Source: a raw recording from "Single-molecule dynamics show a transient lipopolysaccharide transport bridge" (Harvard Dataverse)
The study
The authors label one subunit of the LPS transport machine (LptA, B, C, D or E), which carries LPS from the inner to the outer membrane, and film it in bacteria (inferred to be live Escherichia coli) under several conditions.

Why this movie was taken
It is one of several recordings of LptB, the cytoplasmic ATPase of the inner-membrane complex, in cells treated with an LPS-synthesis (LpxC) inhibitor, with untreated controls filmed separately. Subunit and treatment are inferred from file names; tag, dye, compound, dose and duration are unknown. Yellow to white: LptB by TIRF, which lights only the side of each cell next to the coverslip. Blue: cell bodies from one inverted phase-contrast still taken about 19 s earlier and repeated in every frame, so it cannot show change and may be offset. 150 frames, 0.10 s apart (0 to 15.2 s), the start of a 51 s recording; no stimulus during it. Crop 30.7 µm wide, 0.080 µm per pixel; smoothed, static background subtracted, fixed contrast with the brightest objects saturated, no bleach or drift correction. Spots may bleach, blink or leave the lit zone; some may be dye on the glass.

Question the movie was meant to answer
Where is LptB signal in inhibitor-treated cells, and how do its spots move or change in brightness over 15 s?

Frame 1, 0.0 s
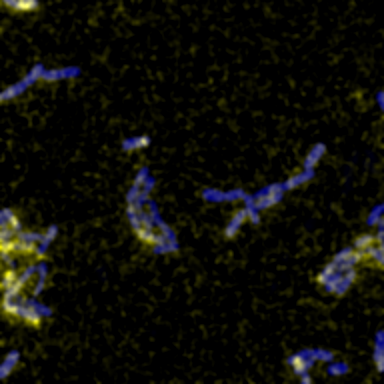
These rods, probably *E. coli*, build LPS at the inner membrane and must carry it across the periplasm to the outer membrane. In the known mechanism, a pair of cytoplasmic LptB ATPases powers LptF and LptG, which extract LPS from the inner membrane and pass it to LptC. LptA then bridges the periplasm to LptD and LptE, which insert LPS into the outer surface. LpxC catalyses the first committed step of lipid A synthesis, so the inhibitor should leave this machine short of cargo; in *E. coli*, blocking LpxC also leads to loss of LptA and LptD, as if the bridge came apart (PMC8727689). The movie can test how LptB behaves then: an LptB complex anchored through a bridge should stay nearly fixed, whereas an unbridged one could wander in the inner membrane.

At the start, LptB signal is very uneven among cells. It is strongest in a cell cut off by the upper border and in the crowded left-edge cells, clear in the right-hand cluster and along one flank of the central clump, and concentrated near one pole of the short isolated rod. The branched chain is about half as bright as the left-edge cells. Differences in labelling or contact with the glass could produce this pattern as well as differences in LptB amount. Some signal lies just outside the cell bodies, perhaps because the earlier outline is offset by about 0.2 µm. Bright patches probably contain many molecules, and one frame cannot reveal their mobility.

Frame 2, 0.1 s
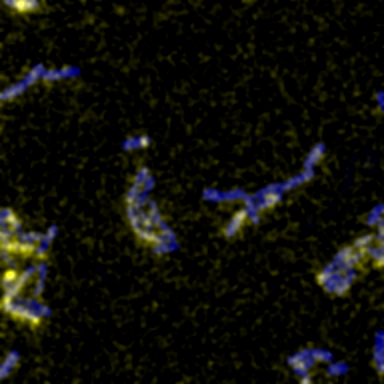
LptB stays concentrated in mostly the same places over this 0.1 s, including the crowded left-edge cells, the bright pole of the short rod and the near end of the right-hand cluster. Such persistence is compatible with bridged complexes, but a slowly diffusing membrane protein would probably move only 0.1 to 0.2 µm in this time, about the size of the optical blur. Anchored and unbridged LptB therefore cannot yet be told apart.

What changes is brightness. One compact LptB spot among the left-edge cells intensifies almost in place, the lower arm of the branched chain gains signal, and the patch in the curved group near the bottom fades. New LptB synthesis is far too slow to explain this. Dye blinking, photon noise, or molecules entering and leaving the thin lit zone are likelier; the fade could also be bleaching. With only two frames, none of these can be read as complexes assembling or separating.

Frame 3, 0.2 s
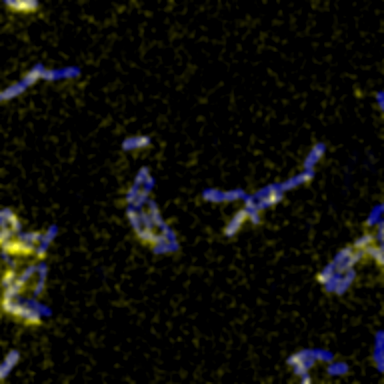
LptB's compact bright spot among the left-edge cells flares for only about one frame: having peaked at 0.1 s, it is now back to roughly its starting level, with a patch still visible in the same place. A brief brightening on top of a persisting patch favours one or a few dyes blinking or bleaching among several molecules, or a brief passage through the lit zone, over a complex assembling and coming apart.

The neighbouring band of LptB brightens at the same moment, but the lost signal probably did not move there. The two sites are over 2 µm apart, so the move would require diffusion above 10 µm²/s, far faster than inner-membrane proteins normally move.

LptB signal at the short rod's pole weakens slightly, within frame-to-frame flicker, while a small spot sharpens mid-way along the branched chain. LptB at the tip of the right-hand cluster holds its position, as a bridged complex would, but 0.2 s is still too short to exclude slow wandering. Nothing here yet shows a response to LPS shortage.

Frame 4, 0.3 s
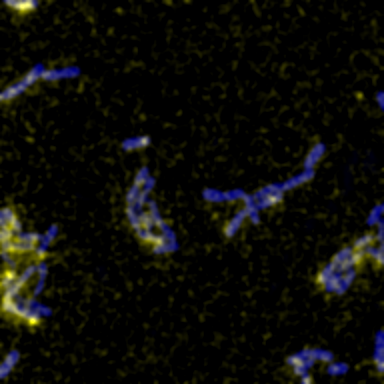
LptB signal again redistributes among the crowded left-edge cells within one frame. The band that brightened at 0.2 s has largely faded, while LptB at the lower edge of the group sharpens into a compact bright spot and a second spot between them strengthens. The lower spot is roughly 6 µm from the faded band, so the same molecules almost certainly did not travel there. Independent blinking, bleaching or passage through the lit zone remains likelier.

One earlier point needs qualifying: the membrane-protein speed limit applies only to LptB bound to LptF and LptG. Unbound LptB would be cytoplasmic and could spread a micrometre or so per frame, so a brief, elongated flare might include free LptB, though this is a guess.

LptB at the right-hand cluster's tip and the short rod's pole persists in place, consistent with slow or anchored complexes. Signal in the central clump rises slightly, within frame-to-frame flicker.

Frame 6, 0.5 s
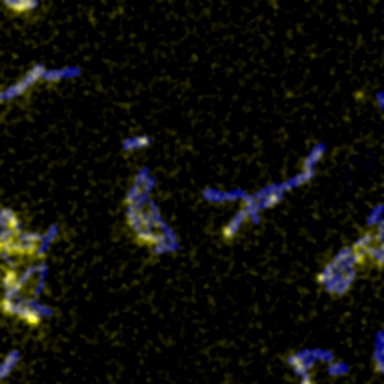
LptB at the lower edge of the left-edge cells behaves as a slow or held complex would: its compact bright spot lasts through all three frames, moving no more than about 0.2 µm, close to the optical blur. LptB at the right-hand cluster's tip likewise stays put. Free cytoplasmic LptB should spread away within a frame, so these pools are probably membrane-bound. Unbridged complexes that diffuse slowly, or immobile aggregates, would look the same.

LptB signal in the band that faded at 0.3 s returns at 0.4 s and remains at 0.5 s. Permanent bleaching alone therefore cannot explain that dip; blinking, noise or re-entry into the lit zone can. LptB in the branched chain's mid-way spot similarly dims and recovers in place, and a new compact spot appears at the lower arm's tip only at 0.5 s. A cell-free spot flickers too, hinting that dye or noise alone can do this.

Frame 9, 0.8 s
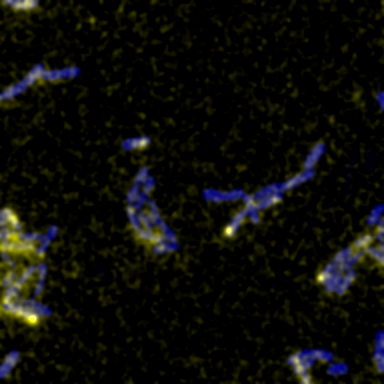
LptB at several sites now looks held rather than wandering. The compact spot at the lower edge of the left-edge cells has stayed within about 0.2 µm since 0.3 s, and LptB at the right-hand cluster's tip is equally fixed. A typical inner-membrane protein, diffusing at about 0.1 µm²/s, would drift roughly 0.4 µm in half a second, so these pools are probably slower than that. Bridging to the outer membrane would explain this, but so would aggregates, dye on the glass, or a cluster whose centre stays put while molecules exchange. Cell tips also confine movement.

LptB at the tip of the branched chain's lower arm, new at 0.5 s, persists through 0.8 s and ends brighter, unlike the one-frame flare. A molecule may have been captured there, or a dye switched on. Elsewhere, the patch between the left-edge bands is gone by 0.6 s, and the chain's mid-way spot brightens and then weakens by 0.8 s, so fixed and transient signals coexist.

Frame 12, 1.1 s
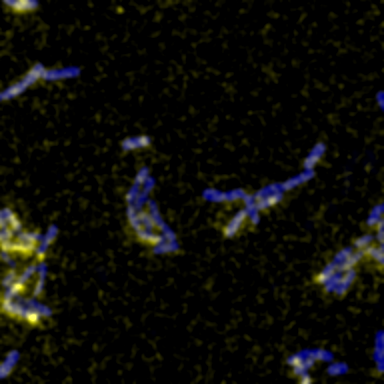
LptB is showing both brief and longer-lasting localisation. At the lower edge of the left-edge cells, its compact spot has now held for 0.8 s, shifting by only about the optical blur. Free diffusion at 0.1 µm²/s would typically carry it over 0.5 µm, which strengthens the case for a held or confined pool, though not specifically for a bridge to LptC and LptA.

LptB at the tip of the branched chain's lower arm behaves differently: its spot dims abruptly by 0.9 s, leaving weak signal spread along the arm, after a stay of only about 0.4 s. The complex may have let go and wandered, but a dye switching off over dim neighbours would look the same, so this cannot be counted as bridge breakage.

Elsewhere, LptB brightens into a spot between the left-edge cells over 1.0 to 1.1 s, while a spot in the central clump is prominent only at 1.0 s. A cell-free spot also lasts two frames, so such brief appearances need not reflect Lpt assembly.

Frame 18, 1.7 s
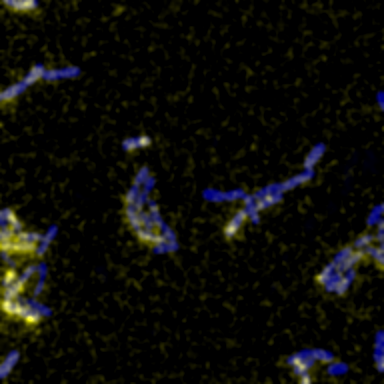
LptB keeps returning to the same places, so recurring sites now stand out more than long journeys. At the tip of the branched chain's lower arm, LptB signal, dim since 0.9 s, is strong again at 1.5 s and lasts through 1.7 s within about the optical blur of its earlier position. This weakens the earlier idea that a complex let go and wandered. A held molecule whose dye blinks is simpler, although a site that catches successive molecules, or a pole that confines them, would also fit.

LptB at the lower edge of the left-edge cells has now held for 1.4 s, when free diffusion at 0.1 µm²/s would typically carry it about 0.75 µm. Among these cells, one spot flares only at 1.2 s, and another fades after 1.3 s. At 1.7 s a third appears about 1.2 µm from the faded one, but it sits where LptB flared at 0.1 s. A second appearance at an old site is therefore likelier than one complex moving between the two. Without untreated cells, neither behaviour can be tied to LPS shortage.

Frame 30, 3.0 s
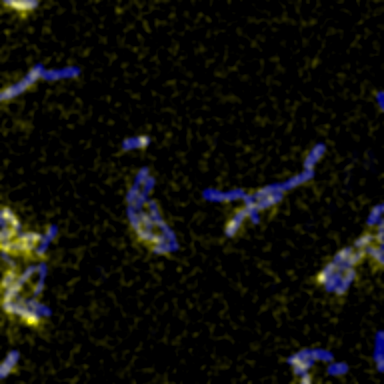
LptB on the branched chain's lower arm now moves: its spot leaves the arm tip and slides about 0.5 µm along the arm between 1.5 and 3.0 s, staying compact and bright to about 2.9 s and passing through intermediate positions before weakening. That pace, equivalent to diffusion of roughly 0.1 µm²/s along the cell, suits LptB in a membrane complex free to wander in the inner membrane, and is hard to reconcile with dye on the glass. It weakens the idea that a fixed pole site holds this LptB, although neighbouring molecules lighting up in sequence could imitate a slide.

LptB at the left-edge cells' lower boundary instead looks like an intermittently visible site. Its compact spot weakens and blurs by 2.1 to 2.3 s, then is bright again at 2.8 s within roughly 0.2 µm of its old position. Blinking of held LptB explains the return most simply, while successive molecules caught there would also fit. As it dims, LptB brightens about 2 µm away, but a membrane-bound complex is unlikely to cover that distance in 0.2 s.

Between these cells, one LptB spot holds from 1.9 to 2.3 s and then fades. Signal was already there at 1.7 s, beside the spot 1.2 µm away, so the two are probably separate sites.

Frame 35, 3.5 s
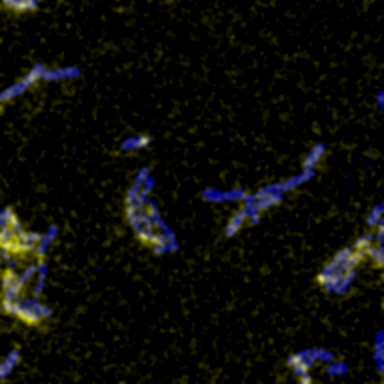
LptB at the lower edge of the left-edge cells again sits in one place and then fades. Its compact spot stays within about 0.2 µm from 3.0 to 3.4 s, then at 3.5 s gives way to a weaker streak along the same cell edge. The streak could be LptB released to slide along the membrane, but dimmer neighbours exposed as a bright dye switches off would look the same, and this site has blurred and recovered before.

LptB along the outer flank of the central clump is elongated at 3.3 to 3.5 s, a patch rather than a point. Several molecules in the membrane, or one moving during each exposure, would fit. By contrast, a flare in the left-edge cells at 3.1 s lasts one frame.

LptB that slid along the branched chain's arm fades into the arm's general signal by about 3.3 s, near where its slide ended, so its later path cannot be followed. LptB at the right-hand cluster's tip remains fixed.

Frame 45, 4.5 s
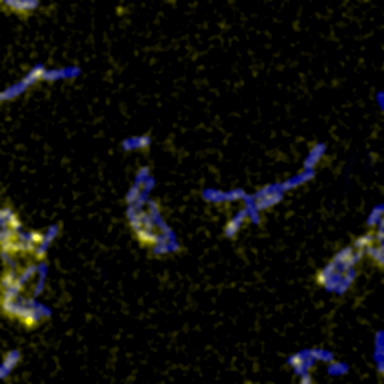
LptB at several sites reappears at fixed addresses rather than travelling between them. At the lower edge of the left-edge cells, the streak at 3.5 s weakens, but a compact spot is back by 3.8 s, broadens and dims to 4.2 s, then is sharp again at 4.3 and 4.5 s, always within about 0.2 µm. This weakens the earlier idea of LptB sliding away at 3.5 s; a held molecule blinking over dimmer neighbours explains the cycle better, though one site catching successive molecules also would.

A second such site shows in the upper left-edge group, where LptB flared at 3.1 s: signal is there again at 3.7 s, fades, returns at 4.2 s and is strongest at 4.4 to 4.5 s, in almost the same place. LptB on the branched chain's arm recovers only faintly, about half a micrometre in from the tip, near where it had slid.

Bridged complexes or aggregates could hold position this way, and dye on the glass is not excluded. A cell-free flash at 4.5 s cautions against reading the chain-bend spot, new in that same frame, as assembly.

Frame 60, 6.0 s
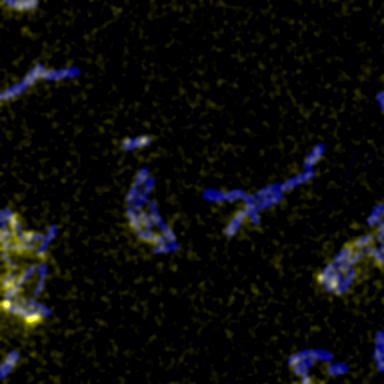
LptB at the lower edge of the left-edge cells still behaves as held or confined, but its position loosens slightly at the end. Its compact spot stays within about 0.2 µm from 4.5 to 5.7 s, when free diffusion at 0.1 µm²/s would typically carry it about 0.7 µm. At 6.0 s it stretches along the cell edge and its centre shifts roughly 0.3 µm. That could be a short slide along the membrane, but a second LptB lighting up beside it would look the same.

LptB at the left chain's bend dims after 4.5 s, returns in place at 5.0 s and fades again. This makes chance noise alone less likely than I suggested, though blinking dye remains possible. In the branched chain, a mid-way LptB spot lasts from 4.7 to 5.3 s, then fades without a visible track away. Bleaching, blinking or departure all fit, so the loss does not demonstrate bridge breakage.

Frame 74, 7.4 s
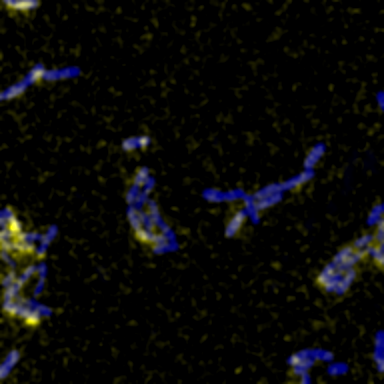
LptB at the bend of the left chain now looks like a recurring site. After fading near 6 s, its spot rebuilds in the same place by 6.5 s, peaks around 6.7 to 7.1 s, and is weaker at 7.2 to 7.4 s. This third appearance argues further against chance noise. A held molecule with a blinking dye fits, as does repeated capture there. If two cells meet at the bend, their poles might also confine LptB, though that is a guess.

LptB at the lower edge of the left-edge cells flickers while its centre creeps outward along the edge by about 0.2 µm between 6.2 and 7.4 s. Slow confined motion, or the changing balance of neighbouring blinking molecules, would fit.

About 2 µm along the same edge, a second LptB spot, visible since 5.7 s, stays compact and in place to 7.0 s and then vanishes within one frame at 7.1 s. So abrupt a loss fits one or a few dyes bleaching or going dark better than a large pool dispersing; whether a bridge broke cannot be told.

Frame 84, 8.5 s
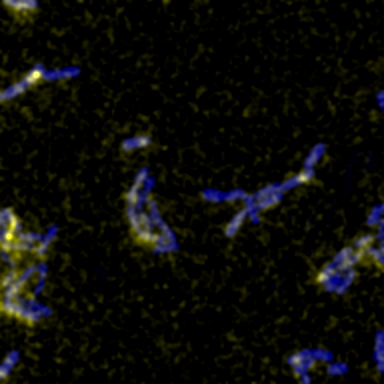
LptB now also lingers at a second place where two cells appear to meet: at the outer kink of the branched chain, a spot emerges by 8.0 s and holds through 8.5 s within about the optical blur, ending brightest. LptB at the left chain's bend returns by 7.7 s, dips at 8.0 s and recovers in place. Both sites strengthen my guess that adjoining poles or a division site confine LptB, but two examples are few, and held molecules with blinking dyes would also fit.

LptB at the lower edge of the left-edge cells dims at 7.8 s, is bright again from 8.0 to 8.3 s and is weak at 8.5 s, shifting no more than about 0.2 µm, consistent with blinking or molecular exchange. In the upper left-edge group, a compact spot appears at 8.5 s about 0.9 µm from the earlier one. Weaker signal remains at the old site, so a second LptB site is likelier than a jump. No loss here demonstrates bridge breakage.

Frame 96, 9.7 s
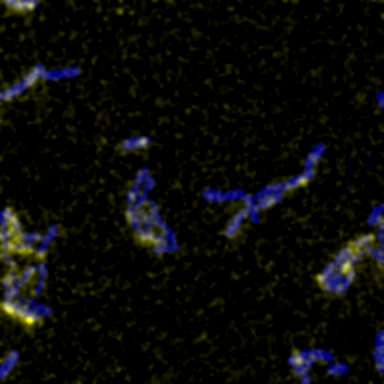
LptB signal is again lost and regained at fixed sites rather than seen travelling. At the left chain's bend, LptB stays bright to 8.9 s, weakens at 9.1 s and is nearly gone by 9.3 s, with no visible track away. Bleaching, a dark dye, or release followed by fast spreading all fit, so this does not show a bridge breaking. LptB at the branched chain's outer kink dims by 8.7 s and flickers, ending about 0.3 µm from its 8.5 s position, which is weak evidence for confined motion there.

At the lower edge of the left-edge cells, LptB rebuilds in place and is brightest at 9.5 s, so this site still regains signal after many dimmings. A streak along that edge at 9.7 s probably reflects neighbouring molecules.

In the upper left-edge group, the compact 8.5 s spot is gone by 8.7 s, while others flash 1 to 2 µm away, too far for one membrane-bound complex. LptB's older site there brightens again at 8.9 and 9.5 s, supporting two separate sites.

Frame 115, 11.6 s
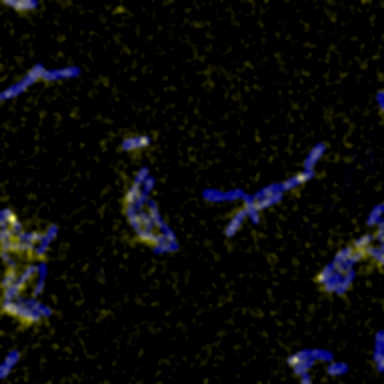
LptB at the lower edge of the left-edge cells goes through its strongest rise and fall so far, and shifts before it is lost. The spot grows larger and brighter to 10.3 s, then its centre moves inward along the cell edge by about 0.4 µm between 10.3 and 11.2 s while still bright, and by 11.4 s only a dim, diffuse streak remains. Several labelled LptB molecules may overlap there, though saturation prevents counting them. The shift could be a slow slide within the membrane, or the outermost molecules going dark before the inner ones. Bleaching, dark dyes or departure could then explain the final loss.

LptB in the upper left-edge group forms a compact spot at 9.9 to 10.3 s, fades at 10.6 s, then returns in place from 11.0 to 11.6 s, another recurring site. At the branched chain's outer kink, LptB persists throughout within about 0.3 µm, strengthening the case for confinement there. The left chain's bend stays weak apart from a one-frame flash at 10.7 s.

LptB at the right-hand cluster's tip dims, flares at 11.0 s and dims again, so its position is steadier than its brightness. A bridge, an aggregate or glass-bound dye could each hold it.

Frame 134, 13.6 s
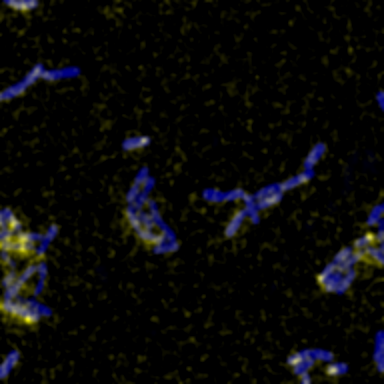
LptB at the lower edge of the left-edge cells recovers only partly from its deep dimming. Signal strengthens by 11.9 s, dips again around 12.6 to 13.0 s, then a compact spot is back near its old position at 13.5 to 13.6 s, clearly weaker than before 11.2 s. The partial return means dyes recovering, or fresh molecules arriving in a persistent LptB pool, must contribute; the part that stays missing could be bleached or departed LptB. About 2 µm along the same edge, LptB flares for about 0.3 s around 13.4 s, at the site that went dark at 7.1 s.

In the upper left-edge group, LptB's recurring spot weakens at 11.9 s, returns at 12.0 to 12.2 s and is lost by 12.6 s, as the band about 2 µm below brightens. That distance in 0.4 s is too far for a typical membrane-bound complex, so separate molecules are likelier.

LptB at the branched chain's outer kink stays in place but flickers, then is lost by 13.6 s without a visible track, after a stay of about 5.5 s. Conversely, a new spot appears on the small cell near the bottom at about 12.9 to 13.0 s and is still there at 13.6 s. Switching on, entry into the lit zone and capture remain indistinguishable.

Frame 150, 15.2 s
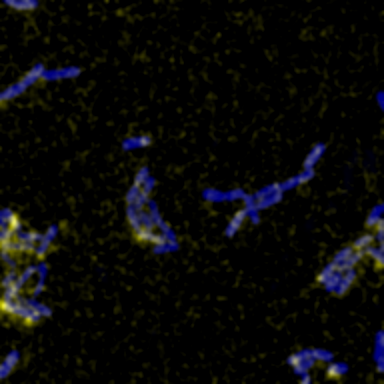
LptB ends the 15 s still concentrated at particular sites whose brightness has varied more than their position, but with less signal overall: the cells together have lost about 30% since the start, most simply by bleaching. The loss is uneven. LptB at the short rod's pole and the right-hand cluster's tip has stayed within about 0.1 µm throughout and barely dimmed, as an aggregate, a many-molecule pool or a steady emitter stuck to the glass might, so these two are not clean evidence for bridges.

At the left-edge cells' lower boundary, LptB dims at 13.9 s and weakens again at 14.7 s, but a weak spot is back by 14.9 s, within about 0.2 µm. A second spot, about 2 µm along that edge, is bright at 14.0 to 14.5 s while signal remains at the first, so these are separate pools, the second one recurring. In the upper group, the band weakens as LptB above it strengthens by 15.2 s, with no visible transfer.

LptB on the small cell near the bottom has persisted for about 2.2 s, making a passing flash unlikely, although so short a cell also limits wandering. Held complexes with blinking dyes, or exchange at confined sites, fit most sites, but not the arm-tip LptB that slid earlier. Whether bridges hold LptB, and whether LPS shortage alters this, needs longer tracks and untreated cells.

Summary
In the known mechanism, paired LptB ATPases power LptF and LptG, which extract LPS from the inner membrane and pass it through LptC and LptA to LptD and LptE in the outer membrane. In *E. coli*, blocking LpxC leads to loss of LptA and LptD (PMC8727689), so bridges may be fewer here. A bridged LptB should stay nearly fixed, while an unbridged one could wander.

In these inhibitor-treated cells, LptB mostly returned to the same sites while its brightness rose and fell. LptB at the right-hand cluster's tip and the short rod's pole stayed within about 0.1 µm for 15 s and barely dimmed. At the lower edge of the left-edge cells it came and went (3.5, 8.5, 11.6 s) and wandered several tenths of a micrometre, including about 0.4 µm inward from 10.3 to 11.2 s before a lasting drop. At the branched chain's arm tip, LptB appeared at 0.5 s, dimmed by 0.9 s, returned at 1.5 s, then slid about 0.5 µm along the arm by 3.0 s and faded. At the left chain's bend, it came and went between 4.5 and 9.3 s; at the branched chain's outer kink it lasted from 8.0 to about 13.5 s. Other flares lasted one or two frames. No spot could be followed beyond about half a micrometre.

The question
The movie answers this partly. LptB signal fills most cell bodies as an uneven haze, strongest in a cell at the upper border and the crowded left-edge cells, with compact spots at some poles, bends and edges. Recognisable spots mostly stay within 0.2 to 0.4 µm, while their brightness changes over 0.1 s to several seconds. Total signal falls about 30%, probably largely by bleaching, since two recordings of untreated cells lose as much. Full recovery at 3.8 s and partial recovery at 13.6 s show that permanent bleaching cannot explain every loss. Holding position does not prove a bridge: TonB, an inner-membrane protein, was confined within about 0.27 µm even without its outer-membrane partner's ligand (PMC5147803). Trackable spots in untreated cells are similarly slow, so the inhibitor has no clear effect on these held spots. Fast LptB would be missed as blur.

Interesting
1. LptB on the branched chain's arm moved through intermediate positions (1.5 to 3.0 s), at roughly 0.1 µm²/s, near published rates for inner-membrane proteins (0.13 µm²/s for TatA, PMC4276291). I am fairly confident of the displacement, less that it was one unbridged complex. Faster imaging of sparsely labelled cells, with LptD co-imaged, would test this.

2. LptB forms bright spots against dim cell bodies in untreated recordings, but fills the cell bodies in three inhibitor recordings. In this movie the brightest tenth of cell area holds about a quarter of the signal, against about half in two untreated recordings. Fewer bridges could leave more LptB mobile and blurred, but LptB amount, labelling, batch and display scaling could do the same; confidence in a biological cause is low. Matched exposure, an unlabelled strain and LptB blots would help.

3. LptB reappears in place after dark intervals, and lingers at bends where cells may meet (left chain's bend, 6.5 to 9.0 s; outer kink, 8.0 to 13.5 s). One held molecule may blink, or a site may catch successive ones. Fixed cells would show the dye's own blinking; two-colour LptB labelling would test exchange, and FtsZ would mark division sites.

